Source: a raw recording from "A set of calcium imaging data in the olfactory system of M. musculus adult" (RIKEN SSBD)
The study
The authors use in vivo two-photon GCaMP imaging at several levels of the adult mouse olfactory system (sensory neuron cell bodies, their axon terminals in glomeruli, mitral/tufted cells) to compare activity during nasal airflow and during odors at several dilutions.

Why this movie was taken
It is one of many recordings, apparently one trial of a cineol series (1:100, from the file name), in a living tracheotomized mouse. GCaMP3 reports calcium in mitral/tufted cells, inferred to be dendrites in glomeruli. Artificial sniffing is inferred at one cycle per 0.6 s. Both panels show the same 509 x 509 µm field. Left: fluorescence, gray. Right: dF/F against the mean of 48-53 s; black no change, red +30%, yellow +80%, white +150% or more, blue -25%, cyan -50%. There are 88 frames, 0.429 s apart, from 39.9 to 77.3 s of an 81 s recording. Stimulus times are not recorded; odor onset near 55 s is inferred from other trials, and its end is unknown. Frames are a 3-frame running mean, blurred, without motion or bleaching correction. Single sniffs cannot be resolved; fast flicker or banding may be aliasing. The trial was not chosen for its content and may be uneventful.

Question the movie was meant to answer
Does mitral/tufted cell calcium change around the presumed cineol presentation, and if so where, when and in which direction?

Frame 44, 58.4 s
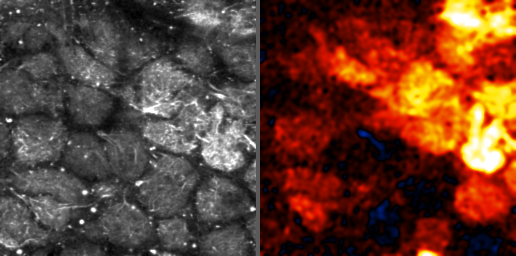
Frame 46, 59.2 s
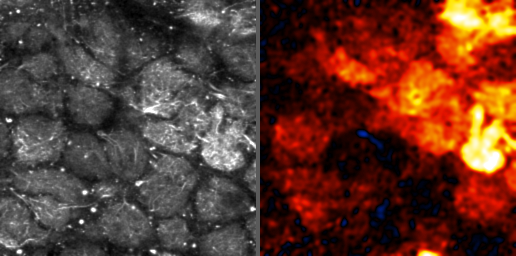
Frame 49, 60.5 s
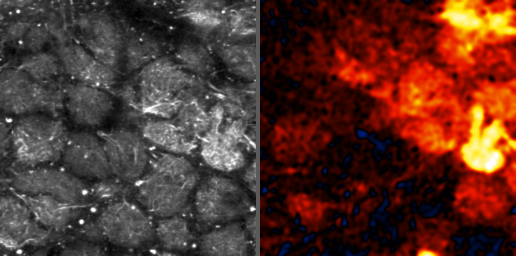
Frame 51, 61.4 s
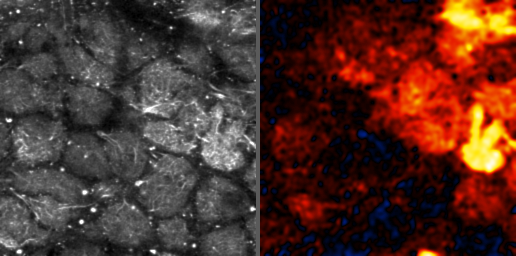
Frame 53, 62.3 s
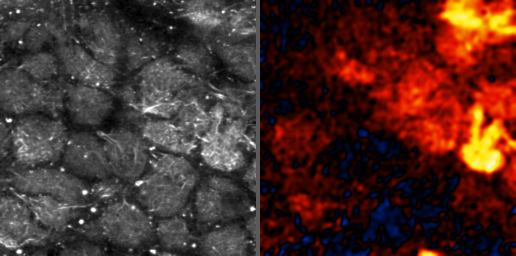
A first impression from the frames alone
The post-odor undershoot seems to follow how much a glomerulus adapted, not how strongly it responded. Seen: the territory above the leading tuft is near the top of the scale at 56.7 s, fades strongly by 62.3 s, and later sinks deepest (about -9%). The partly dark glomerulus falls from about +35-50% to +8% by 62.3 s, then undershoots to about -9%. The leading tuft and the brightest field-edge territories respond most but decline slowly, and they show no comparable sustained dip. Inference: adaptation during the odor and the later loss of signal may share one cause, such as desensitized sensory neurons losing airflow drive or lasting presynaptic inhibition. A rebound that simply scaled with calcium load would predict the opposite ranking. Only a few glomeruli support this, and residual strands could mask an undershoot in the leading tuft.

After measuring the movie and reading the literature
After-odor dip does not simply follow adaptation
After a smell ends, about half of the measured patches in one mouse's olfactory bulb dim a few percent below their starting level on all three trials, but how far they sink is not clearly predicted by how much their response faded, and three patches that barely responded sink as well.

The tests that would settle the cause, airflow paused after the odor and imaging of sensory axon terminals, cannot be run on these files. What can be tested is whether the dip is real and whether it follows adaptation.

When the presumed cineol pulse ends near 68 s, mitral/tufted calcium signal falls below its pre-odor level in 15 of 31 measured regions on all three trials; a pre-odor control window gives none. The dip falls in the same places (trial-to-trial r 0.59-0.79; control window 0.08-0.31). The reader's main examples are right: the territory above the leading tuft goes from +113% to +31% and then -7.8%, while the tuft body ends near zero. The bright upper-right territories, said not to dip, do so on every trial.

The proposed rule is not supported. Among responders, fading and dip correlate at -0.22 to -0.28 per trial and -0.38 (p 0.12) on average; none of 16 analysis variants was significant, nor was the analysis with regions of one glomerulus merged (n=14, p 0.13). A true correlation of 0.7 would very likely have been found, one of 0.5 only half the time. With peak held fixed, fading has a partial correlation of about -0.4 to -0.5, close to but short of significance. Two regions fade strongly and hardly dip, two fade little and dip clearly, and three that barely respond dip by 5-7% on average, though only about 3% in the main movie. Peak response predicts no better among responders, although across all regions it does so in the main movie alone.

The cause is inferred. A loss of ongoing drive or lasting inhibition, limited by prior activity, fits the patchiness and known non-uniform basal activity, and suppression of these cells often goes with reduced glutamate input. My own proxy for prior activity gave conflicting results, and one weak responder begins to fall during the odor.

Could processing create it? The three-frame average cannot produce a dip lasting several seconds. The undershoot itself is far from clipping, but 1-12% of pixels in the tuft and some other bright regions are clipped at the peak, so their fading is underestimated; the unsubtracted detector offset shrinks all percentages. Choice of offset did not change the conclusion. A tissue shift below 1 um occurs on every trial and some sharpness measures fall; registration hardly alters the map, but a small focus change, blood absorption or an airflow change cannot be excluded.

Nearest opened work already links suppression to reduced drive. What is left is a repeatable dip map in one field of one animal.

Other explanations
1. Adaptation and dip share one cause (reader), about 20%. For: right sign in 3 of 3 trials; with peak held fixed about -0.4 to -0.5. Against: 0 of 16 variants significant, n=14 merged p 0.13, clear exceptions both ways. A moderate relation stays possible, as power for 0.5 is only 52%.
2. Focus shift or movement, about 15%. For: odor-locked in-plane shift of about 0.4-0.5 px (0.9 um) in 3 of 3 trials, not fully returned; puncta windows fall 2.2-4.6%; sharpness falls 9-10% at 62-66 s in one non-responding ROI in all trials and 8-10% late in another in the main movie. Against: registration hardly changes the dip map (r 0.98-0.99, largest single-ROI change 2.7 points); nearby ROIs differ in sign (-6.9% vs +0.9%). Z-shift not excluded.
3. Odor-evoked blood absorption, about 10%. For: slow and patchy. Against: dark gaps fall only 0.6-1.4%. Not tested directly.
4. Lower airflow after the odor valve closes, about 10%. No flow trace; not testable.
5. Bleaching or calcium-load rebound as the main cause, about 5% together: several ROIs stay flat; no relation to peak, though residual strands and clipped pixels blur the tuft.

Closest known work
Nearest: PMC8059884 (opened, selected passages). Same: adaptation onto mitral/tufted dendrites is common and varied; suppression below baseline often goes with reduced glutamate, possibly from OSN adaptation or lost ongoing drive. Differs: the passages read do not relate post-odor dip to fading per glomerulus. Left as new: only the repeatable post-odor dip map and its lack of a strong link to fading, in one field.
PMC4585128 (opened): 30 s odor reduces later glomerular responses for minutes, mainly by peripheral adaptation; it measures later test responses, not a baseline dip.
PMC13116878 (opened): non-uniform basal glomerular activity partly driven by airflow; no post-odor dip in the passages read.
PMC3610170 (opened): habituation of mitral/tufted glomerular signal and sniff changes at offset; no dip-adaptation comparison in the passages read.
PMC6397952 (opened): concentration-change coding and adaptation in spikes; general resemblance.
PMC7335155 (not opened, abstract): antagonistic odor interactions in OSNs.

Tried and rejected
Two baselines, two dip windows, black level kept or removed, flat-ROI trend subtracted: 16 variants, conclusion unchanged. Cross-trial prediction. Merged ROIs, pre-odor control window, planted-correlation power test, registration comparison, clipping check. Tuft removed: fading -0.18, peak -0.43 (p 0.11), which leans toward peak rather than fading. Fading measured against the post-odor baseline: -0.27, p 0.28. Across all 31 ROIs in the main movie dip does correlate with peak (-0.57, p 0.001), but not in the other two trials (-0.26, -0.25). Pre-odor fluctuation as predictor: SD positive, lag-4 autocovariance null. Puncta brighten with odor, so they are not clean inert markers.

